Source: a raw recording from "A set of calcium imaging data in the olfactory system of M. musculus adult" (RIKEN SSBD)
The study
In vivo two-photon GCaMP imaging of sensory neuron cell bodies, their axon terminals in olfactory bulb glomeruli, and mitral/tufted (M/T) cells, comparing activity during nasal airflow and during odors at several dilutions.

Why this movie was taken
It is one trial of a concentration series with amyl acetate, ethyl hexanoate and blank trials. A tracheotomized living mouse expresses GCaMP3 (brighter when calcium rises) in M/T cells, probably dendrites in glomeruli (inferred). Odor: amyl acetate 1:2700 (from the file label). Artificial sniffing, one cycle per 0.6 s (inferred). Stimulus times are not recorded; onset near 55 s is inferred from sampled trials of the series, and offset is unknown. Both panels show the same 509 x 24 µm strip, 0.66 µm per pixel. Top: fluorescence in gray, fixed contrast. Bottom: dF/F against the mean of 48-53 s, 4 µm blur: black no change, red +30%, yellow +80%, white +150% or more, blue -25%, cyan -50%. 207 frames, 0.106 s apart, each the mean of 3 scans, cover 48.0-69.8 s of a 73 s recording. No motion or bleaching correction; detector offset not subtracted.

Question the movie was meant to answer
Does fluorescence in the strip change during the trial, and if so when, where, in which direction, and with any relation to the sniff cycle?

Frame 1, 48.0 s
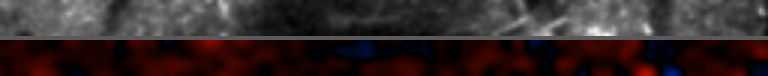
Mitral and tufted cells, the output neurons of the olfactory bulb, are near rest here, before the inferred odor onset. Each of these cells typically sends a primary dendrite into one glomerulus, where its tuft receives glutamate from sensory axons that all express the same odorant receptor. Periglomerular and short-axon cells shape that input, so an odor can excite some glomeruli and suppress others. GCaMP3 reports the calcium that enters dendrites during synaptic drive and spiking, smoothed over several hundred milliseconds.

Two stretches of bright, mottled neuropil, probably dendritic tufts of different glomeruli, flank a dim central stretch that may be interglomerular tissue or lie under a vessel. Thin, bright processes beside one of them look like dendrites. Calcium is only slightly above its 48-53 s mean over much of the strip, with small scattered dips. This could be ongoing activity, one phase of the sniff rhythm, or noise; the strongest spot sits beside a dip at a bright edge, as slight tissue movement would produce.

Because the tracheotomy separates breathing from nasal airflow, the experiment can test whether dilute amyl acetate changes calcium beyond what airflow alone evokes. Sensory neurons can also respond to airflow pressure, so this baseline need not be silent.

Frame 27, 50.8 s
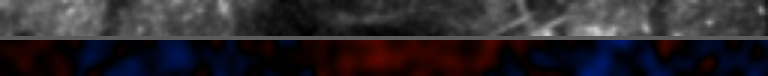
The mitral and tufted dendrites show no lasting change before the inferred odor onset, but their calcium pulses about every 0.6 s, matching the inferred sniff period. The neuropil on the far side of the dim stretch swings by roughly 5-10% around its mean, peaking near 48.5, 49.1, 49.7 and 50.3 s. The bright tuft region beside the thin dendrites follows slightly later and less regularly, lowest at 48.8 s and highest at 49.8 s. Airflow alone can pace this output: in rats, deodorized air passing through the nose evokes a slow bulbar rhythm that is absent without flow (PMC3027679). The same pulsing runs through a no-odor trial of this series, so it does not need amyl acetate.

Movement remains an alternative, because the dim stretch swings too and almost the whole strip dips together near 49.4 s. The tissue hardly shifts along the strip, but a small focal displacement in step with the airflow could add to the rhythm. An odor response should outlast and exceed these pulses, or change their phase.

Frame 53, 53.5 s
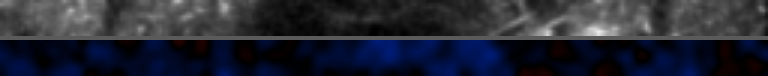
The mitral and tufted dendrites keep pulsing at the 0.6 s sniff period, and no glomerular region holds a calcium rise before the inferred odor onset. The neuropil across the dim stretch peaks about 4-8% above its mean near 50.9, 51.5, 52.1, 52.7 and 53.3 s. The bright tuft region beside the thin dendrites pulses slightly later and varies more, from +17% at 51.0 s and +12% at 52.2 s to a burst that only just reaches baseline at 53.4 s. This lag is why the tufts are still raised at 51.2 s while the other neuropil is already low. It suggests that one airflow rhythm drives both regions, each with its own delay and strength.

Movement or focus change may still contribute, since the dim stretch pulses as well. However, it peaks before either tuft region, by up to 0.15 s, which a single simultaneous shift of light or focus would not easily produce. These swings set the level an odor response must exceed.

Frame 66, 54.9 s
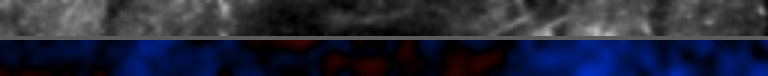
The mitral and tufted dendrites still show no sustained calcium response as the inferred odor onset approaches; two more airflow-paced pulses pass, at about 53.9 and 54.5 s. At the first, the neuropil across the dim stretch rises about 5% above its mean and the bright tuft region beside the thin dendrites about 10%, with its brightest part near +20%. At the second, the neuropil is raised again but the bright tufts only return to just below baseline, and by 54.9 s they are about 10% low. Their drive is weaker on this cycle, but the trough is no deeper than earlier ones, so it is not yet a suppression.

The neuropil drops from its peak to below its mean within 0.2 s, as it does on other cycles. GCaMP3 can release calcium with a half-time of roughly 0.1 s at body temperature (PMC4630588), so a small repeated fall like this can be neural. The dim stretch pulses with it, so out-of-focus light or slight movement may add to the swing.

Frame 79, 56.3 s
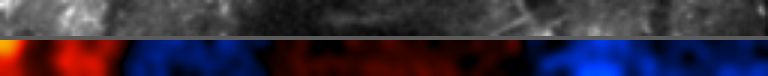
Tufts at the end of the strip farthest from the thin dendrites abruptly gain calcium, probably the first odor-driven excitation. They are slightly below baseline at 56.0 s, but by 56.3 s the outermost patch is up by about 37% and its inner neighbour by about 23%. The rise stops at a dark gap, and the neuropil beyond it sits about 8% low just when its next airflow-paced pulse is due. The neuropil past the thin dendrites and bright tufts misses that pulse too. Excitation in one place and lost pulses elsewhere, with sharp borders, fit glomerulus-specific input and inhibition better than movement. In a no-odor trial the inner patch also rises, by about 30-40%, while the outermost hardly does, so only the outermost rise is clearly linked to amyl acetate.

The bright tuft region beside the thin dendrites sinks below its earlier range from about 55.4 s, averaging nearly 20% low by 56.1 s, and its pulsing fades. Periglomerular or short-axon inhibition could be reducing its ongoing activity. However, this starts over half a second before the excitation, so a lull in its drive remains possible.

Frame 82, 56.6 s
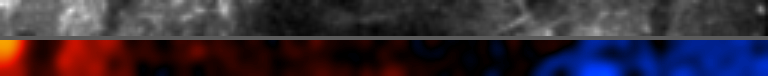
The tufts at the end of the strip farthest from the thin dendrites hold their calcium rise, which favours sensory excitation over a one-frame flicker. Their two strongest patches are highest near 56.4 s, at about +40% and +30%, and only slightly lower by 56.6 s, with a weakly raised band between them. They may be unevenly driven parts of one glomerulus or two neighbours. The hold lasts only about half a sniff cycle, so GCaMP3's decay after one burst could also contribute.

Beyond the dark gap, the adjoining neuropil returns from slightly low to about +5%, late for its usual pulse. The tuft region beside the thin dendrites stays about 15% low, and the neuropil past it sinks from 8% to about 14% low, below any of its earlier troughs. Lateral inhibition through periglomerular or short-axon cells could hold tonic calcium down in both while other glomeruli are excited. The dendrites hardly move along the strip, but a slow focus tilt could also give opposite signs at the two ends.

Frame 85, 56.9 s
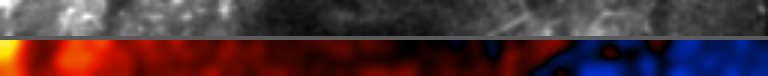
The tufts at the end of the strip farthest from the thin dendrites gain calcium in a second step. After the slight sag at 56.5-56.6 s, the outermost patch climbs to about +60%, with its brightest part above +90%, and its neighbour to about +35%, both still high at 56.9 s. This far exceeds the pre-odor swings, so odor-driven excitation is the likeliest cause in the outermost patch; the inner one also rises without odor in the blank trial. A new burst of sensory input adding to GCaMP3's decay would give such steps, and their spacing, roughly one sniff cycle, fits the airflow rhythm already present before the odor.

Beyond the dark gap, the adjoining neuropil rises more slowly, to about +15%, probably from weaker or later drive. The dim stretch is also faintly raised, which could be scattered light.

The tuft region beside the dendrites eases slightly, from about 13% to 7% low, as the far end brightens, while the neuropil past it stays about 12% low. The partial recovery of one as the other holds weakens the focus-tilt explanation, and gives no sign that inhibition of the bright tufts grows with the excitation.

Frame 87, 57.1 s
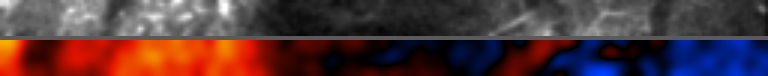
The tufts beyond the dark gap now become strongly excited, about half a sniff cycle after the far end's second step. Calcium there climbs from about +16% at 56.9 s to +26% at 57.0 s and +42% at 57.1 s, with brighter patches near +55%. The mottled tufts brighten in place and the rise stops where the dim stretch begins, so movement is an unlikely cause. The same region also follows the outermost patch, with a longer delay, when amyl acetate is given at 1:300.

Meanwhile the outermost patch sags from about +60% to +43%, and its neighbour also falls. This opposite timing supports at least two glomeruli with different response latencies, probably because their receptors differ in sensitivity to amyl acetate or because local inhibition, hinted at by the missed pulse before this rise, delays one.

The dim stretch slips back toward baseline beside the brightening tufts, which weakens my scattered-light explanation. The tuft region beside the thin dendrites stays about 6-7% low on average, more at its brightest edge, and the neuropil past it about 13% low.

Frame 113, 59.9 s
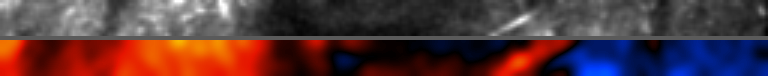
The odor-driven excitation now persists for over 3 s, and both excited tuft regions pulse with the 0.6 s sniff cycle but at different phases. Beyond the dark gap, calcium swings between about +40% and +60%, peaking at 57.2, 57.7, 58.4, 59.0 and 59.5 s. The outermost tufts peak about 0.2 s after each of these, their maxima falling from about +60% to under +40%. Before the odor the two regions pulsed almost together, so the odor has moved the tufts beyond the gap later by roughly 0.25 s. Receptors reaching threshold at different times in the cycle, or inhibition delaying one glomerulus, could do this.

The tufts beside the thin dendrites stay about 10-13% low, and they and the neuropil past them almost lose their rhythm. Sharp loss of airflow-paced bursts in these regions fits inhibition or lost sensory drive better than movement, which should not spare one tuft and stop another.

One thin dendrite gains calcium gradually, to perhaps +45%, without clear sniff pulses. The same dendrite brightens with amyl acetate at 1:300, which favours calcium entry, although a fine process nearby fades and a small focus shift may contribute.

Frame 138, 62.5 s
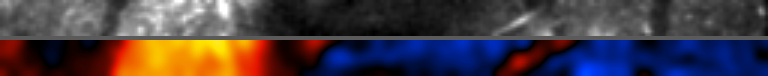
The two excited glomerular regions keep strongly sniff-locked calcium. Beyond the dark gap, the tufts swing from about +40% to +60% on every cycle, with peaks near 60.2, 60.8, 61.3, 62.0 and 62.6 s. The far-end tufts nearly alternate with them, so that at 62.5 s one region is close to its peak while the other is near a trough. Each airflow cycle probably drives both glomeruli, one later than the other. Without an airflow trace, the pacing stays inferred.

The far-end tufts also weaken. From one cycle's peak to another, the outermost patch slips from about +37% to +27% by 62.1 s, and its neighbour approaches baseline by 62.5 s. Receptor adaptation or growing inhibition could cause this; bleaching or odor offset fits poorly because the tufts beyond the gap keep their peaks.

The tufts beside the thin dendrites are about 15% low, nearly 20% in their brightest part, with almost no rhythm, as steady suppression would produce. The neuropil past them stays about 13% low until 62.2 s, then regains a small pulse, so suppression may be starting to lift there first.

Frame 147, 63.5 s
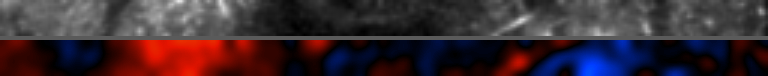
The tufts beyond the dark gap are losing their odor-driven excitation. Their calcium is about +60% at 62.5-62.6 s, then falls to about +50% by 63.0 s and +23% by 63.5 s. The burst expected one sniff cycle after the 62.6 s peak shows only as a slight hold at 63.1-63.2 s. The far-end tufts also fail to recover, their pulses reaching only about +18% at 62.7 s and +11% at 63.4 s.

With both glomeruli losing drive, odor removal is now plausible, although my last note found it a poor fit. The fall would then mix GCaMP3's decay with clearing odor and perhaps weak residual airflow drive. Continued adaptation remains possible. The tufts hold their position as they dim, so movement is unlikely.

As excitation fades, the neuropil past the bright tufts recovers from about 10% low to just below baseline, with its 0.6 s pulses returning. Its suppression therefore probably lifts as the odor drive falls. The tufts beside the thin dendrites remain about 10-15% low, so theirs has not yet lifted.

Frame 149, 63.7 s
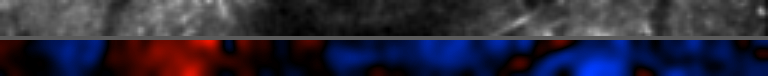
The tufts beyond the dark gap keep losing calcium when their next burst was due. Nearly two sniff cycles after the 62.6 s peak, they ease from about +23% to +13% with no upturn. A missing phase-matched peak supports loss of odor drive, with GCaMP3's decay and clearing odor accounting for the remaining signal, though strong adaptation or inhibition could also silence the burst.

At the far end, the outermost tufts return nearly to baseline and their inner neighbours sink to about 8% low. Lingering inhibition could produce such an undershoot after excitation, but this dip is close to the pre-odor troughs.

The dim stretch and the neuropil past the bright tufts also fall by about 4-5%, at the usual falling phase of the 0.6 s rhythm, so this shared drop is probably airflow-paced rather than a new loss of focus. The tufts beside the dendrites rise briefly to about 9% low at 63.6 s and sink again to 13% low, perhaps a first weak pulse returning; their suppression, if neural, has not lifted.

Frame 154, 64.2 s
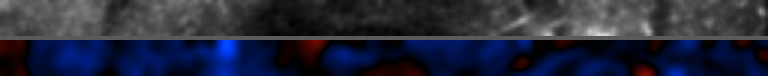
The tufts beside the thin dendrites abruptly regain calcium, probably because odor-linked suppression is lifting. They are about 15% low at 63.8-64.0 s, then come back to within 3% of baseline by 64.2 s. The burst falls at the phase expected from their pre-odor sniff rhythm, so ongoing airflow drive may again reach these dendrites as periglomerular or short-axon inhibition wanes. The tufts brighten in place while the dim stretch dims slightly, so a strip-wide focus change fits poorly, although one burst cannot establish lasting recovery.

The tufts beyond the dark gap finish losing their excitation, falling from about +13% to near baseline at 64.0 s and to about 7% low by 64.2 s. Suppression easing as excitation disappears strengthens the case for odor offset. The dip is deepest at a bright process that is fading at their edge, where a small focus shift may contribute.

The outermost tufts pulse once more, to about +10% at 64.0 s, above their pre-odor swings and near their expected sniff phase, possibly residual odor or airflow drive.

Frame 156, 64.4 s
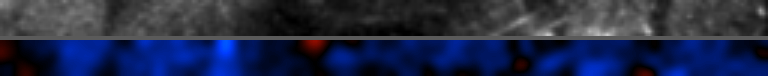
The tufts beside the thin dendrites lose part of the calcium they had just regained, slipping from about 3% to 9% below baseline by 64.4 s. This is the falling phase of their 0.6 s rhythm, and the trough is shallower than during the odor, so it fits a burst of airflow-driven input followed by GCaMP3 decay while suppression weakens. One cycle cannot show how complete the recovery is.

The formerly excited regions give no new burst. The tufts beyond the dark gap sink from 7% to 13% low and the inner far-end tufts from about 9% to 13% low, while the outermost stay near baseline. Lingering inhibition or reduced ongoing drive could hold the first two down.

The dim stretch and the neuropil past the dendrites fall by about 4-5% as well, again at their usual falling phase. A shared airflow-paced change, neural or mechanical, therefore explains part of this dip better than bleaching or slow focus drift, but it does not account for the larger deficit beyond the gap.

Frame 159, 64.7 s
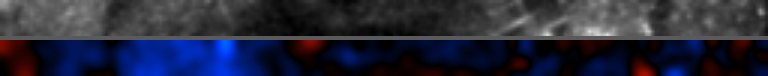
The tufts beside the thin dendrites regain calcium a second time, probably from renewed airflow-driven input as suppression weakens. They are about 11% low at 64.5 s, begin rising at 64.6 s and are near baseline by 64.7 s, about one sniff cycle after their 64.2 s rise. Both rises fall at the phase these tufts had before the odor, which supports a returning sniff rhythm, though the brightening spot at the tuft's edge may reflect slight movement.

The outermost far-end tufts pulse to about +8% at 64.5-64.6 s, one cycle after their 64.0 s rise, consistent with weak residual airflow drive.

The tufts beyond the dark gap sink a little further, to about 15% low, while the dim stretch and the neuropil past the dendrites return toward baseline. That contrast rules out bleaching as the main cause of this undershoot and makes it more local. The missing pulse there suggests that ongoing drive is lost or inhibited, though the deeper dip at the fading process still leaves room for a focus contribution.

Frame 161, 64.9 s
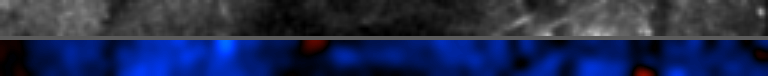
The tufts beside the thin dendrites fall again on schedule, from near baseline at 64.7 s to about 10% below it by 64.9 s. The dim stretch and the neuropil past the dendrites fall with them, as they do at this phase of other 0.6 s cycles. A repeating swing fits airflow-paced input, with GCaMP3 following each small fall, better than a one-off focus change or noise. Because the dim stretch has little neuropil signal of its own, out-of-focus light or slight movement in step with the airflow may add to it.

The tufts beyond the dark gap barely take part, sinking slowly from about 15% to 18% low through both the shared rise and this fall. A sustained local loss of calcium and of sniff pulses, from lingering inhibition or reduced ongoing drive, fits there; slow focus drift alone would not remove the pulses. The outermost tufts ease from about +6% nearly to baseline, as GCaMP3 decay after a weak burst could produce.

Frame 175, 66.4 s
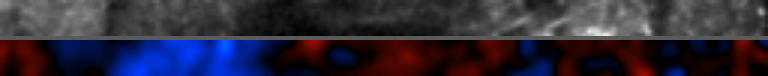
The tufts beyond the dark gap stay below their pre-odor calcium level, about 20% low throughout, and almost lack the 0.6 s pulses that continue in the rest of the strip. This undershoot follows the strongest sustained excitation, so lingering inhibition or depressed sensory input could be silencing their airflow-driven activity. The inner far-end tufts, across the gap, are also about 10% low but still pulse. Bleaching or a uniform focus change should not spare the other regions or abolish pulses in one, although the deepest dip remains at the faded process, where a local tissue shift may contribute.

The tufts beside the thin dendrites recover while pulsing at the sniff period. Their troughs stay about 7-11% low, but their peaks reach baseline or slightly above at 65.3, 65.9 and 66.4 s. Their suppression is probably ending, since the rhythm that faded during the odor is back at nearly its earlier size.

The outermost tufts are slightly raised at 65.2, 65.8 and 66.4 s. The dim stretch pulses with them, so shared airflow drive, scattered light or slight movement could each contribute there.

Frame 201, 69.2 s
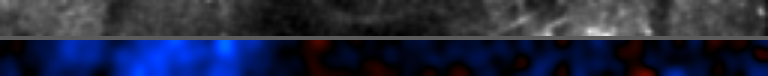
The tufts beyond the dark gap stay about 20% below their pre-odor calcium level, and their sniff pulses remain almost absent. They have now been low for roughly 5 s, far longer than GCaMP3 decay alone would explain. Lingering inhibition, or sensory input depressed after the odor, could hold down their ongoing activity. The same region is also left low, with weak pulses, after amyl acetate at 1:300 but not after a no-odor trial, which makes a coincidental focus drift less likely.

The inner far-end tufts stay about 10% low without a further lasting step, moving between about 5% and 15% low on each cycle. The outermost tufts, once excited to about +60%, remain near baseline, so the depth of the undershoot does not simply follow the peak of the earlier excitation.

The tufts beside the thin dendrites pulse around baseline every 0.6 s, with peaks such as +13% at 66.5 s and +8% at 67.8 and 69.0 s. Their suppression has therefore probably ended, with airflow-paced drive restored at its pre-odor size and phase. The dim stretch pulses as well, slightly earlier, as it did before the odor.

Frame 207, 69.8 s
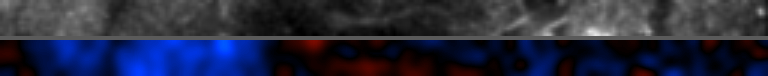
The tufts beyond the dark gap end the movie still about 16-20% below their pre-odor calcium level, so whatever holds them down outlasts the excitation by more than 5 s. The inner far-end tufts stay about 10% low, and the outermost stay near baseline. Lingering inhibition or depressed sensory input remains plausible, but the deepest dip is still at the faded process, so some local focus drift cannot be excluded.

The tufts beside the thin dendrites complete one more sniff-paced pulse, from about 3% low at 69.3 s to +8-10% at 69.5-69.6 s and slightly low again at 69.8 s. The dim stretch rises first, by 69.3-69.4 s, and is already fading when these tufts peak. The same lag was present before the odor, and the pulse is about the size of most pre-odor ones. These tufts have therefore regained their normal airflow rhythm, and their sustained loss has not returned, which supports suppression there having ended. In-step movement could still contribute to the shared swing.

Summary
Mitral and tufted cells carry the olfactory bulb's output. Their dendritic tufts receive receptor-specific sensory input in glomeruli, where local interneurons can inhibit them. GCaMP3 reports the resulting calcium with a lag.

Before the inferred odor onset (48-55 s), calcium pulsed every 0.6 s by about 5-7% in most tufts, probably from airflow. At 56.1-56.3 s the far-end tufts became excited, the outermost reaching about +60% by 56.9 s. The tufts beyond the dark gap followed at 57.0-57.1 s and then swung between +40% and +60%. The two regions pulsed nearly in alternation. Far-end excitation weakened by 62.5 s; the other region's faded from 63.0 s to baseline near 64.0 s, probably through loss of odor drive.

The tufts beside the thin dendrites fell below their earlier range from about 55.4 s and stayed roughly 10-15% low until 64.1 s. The neuropil past them was about 13% low from 56.5 to 62.2 s. Both nearly lost their pulses, then regained them. The tufts beyond the gap ended about 20% low, almost without pulses.

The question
Yes, fluorescence changes in both directions and follows a 0.6 s cycle. It rises in two far-side regions, from 56.1 s and 57.0 s until roughly 63-64 s (56.6 and 62.5 s frames). It falls beside the thin dendrites, starting before the excitation, and in the neuropil past them (59.9 s). A later decrease beyond the gap persists at 64.7 and 69.8 s.

The rhythm is present before, during and after the odor, and throughout a no-odor trial. Its loss in some tufts while neighbours keep pulsing argues against movement as the main cause. Without airflow or valve records, its link to sniffing stays inferred.

Strong excitation of the outermost tufts and those beyond the gap recurs with amyl acetate at 1:300 and not in the blank trial. The inner far-end tufts rise about 30-40% in the blank too, so their response cannot be credited to the odor.

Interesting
1. Before the odor the two excited regions pulse almost together; during it, the tufts beyond the gap shift about 0.25 s later and the outermost about 0.1 s earlier. The 1:300 trial shows similar shifts. Odor may be encoded in sniff phase through receptor sensitivity or inhibition. I am confident of the shift, less of its cause. Recording airflow and imaging sensory terminals alongside M/T tufts would test this.

2. The tufts beyond the gap stay low for over 5 s and their pulse falls from about 6% to 1%, so they may be deaf to airflow after strong drive. A similar undershoot follows amyl acetate 1:300, and ethyl hexanoate leaves one in the glomerulus it excites. Lasting inhibition or depressed sensory release could explain it. My confidence in a neural origin is fairly high, although a faded process leaves some focus doubt. Paired odor pulses and local GABA-receptor block would separate the causes.

3. A thin dendrite brightens, to perhaps +45% near 59.9 s and still raised at 62.5 s, while the tufts beside it are low. It brightens at 1:300 as well, so it may belong to a cell serving another, excited glomerulus. My confidence is moderate, since its surroundings also brighten, more briefly, in the blank. Volumetric imaging and tracing would show its parent glomerulus.

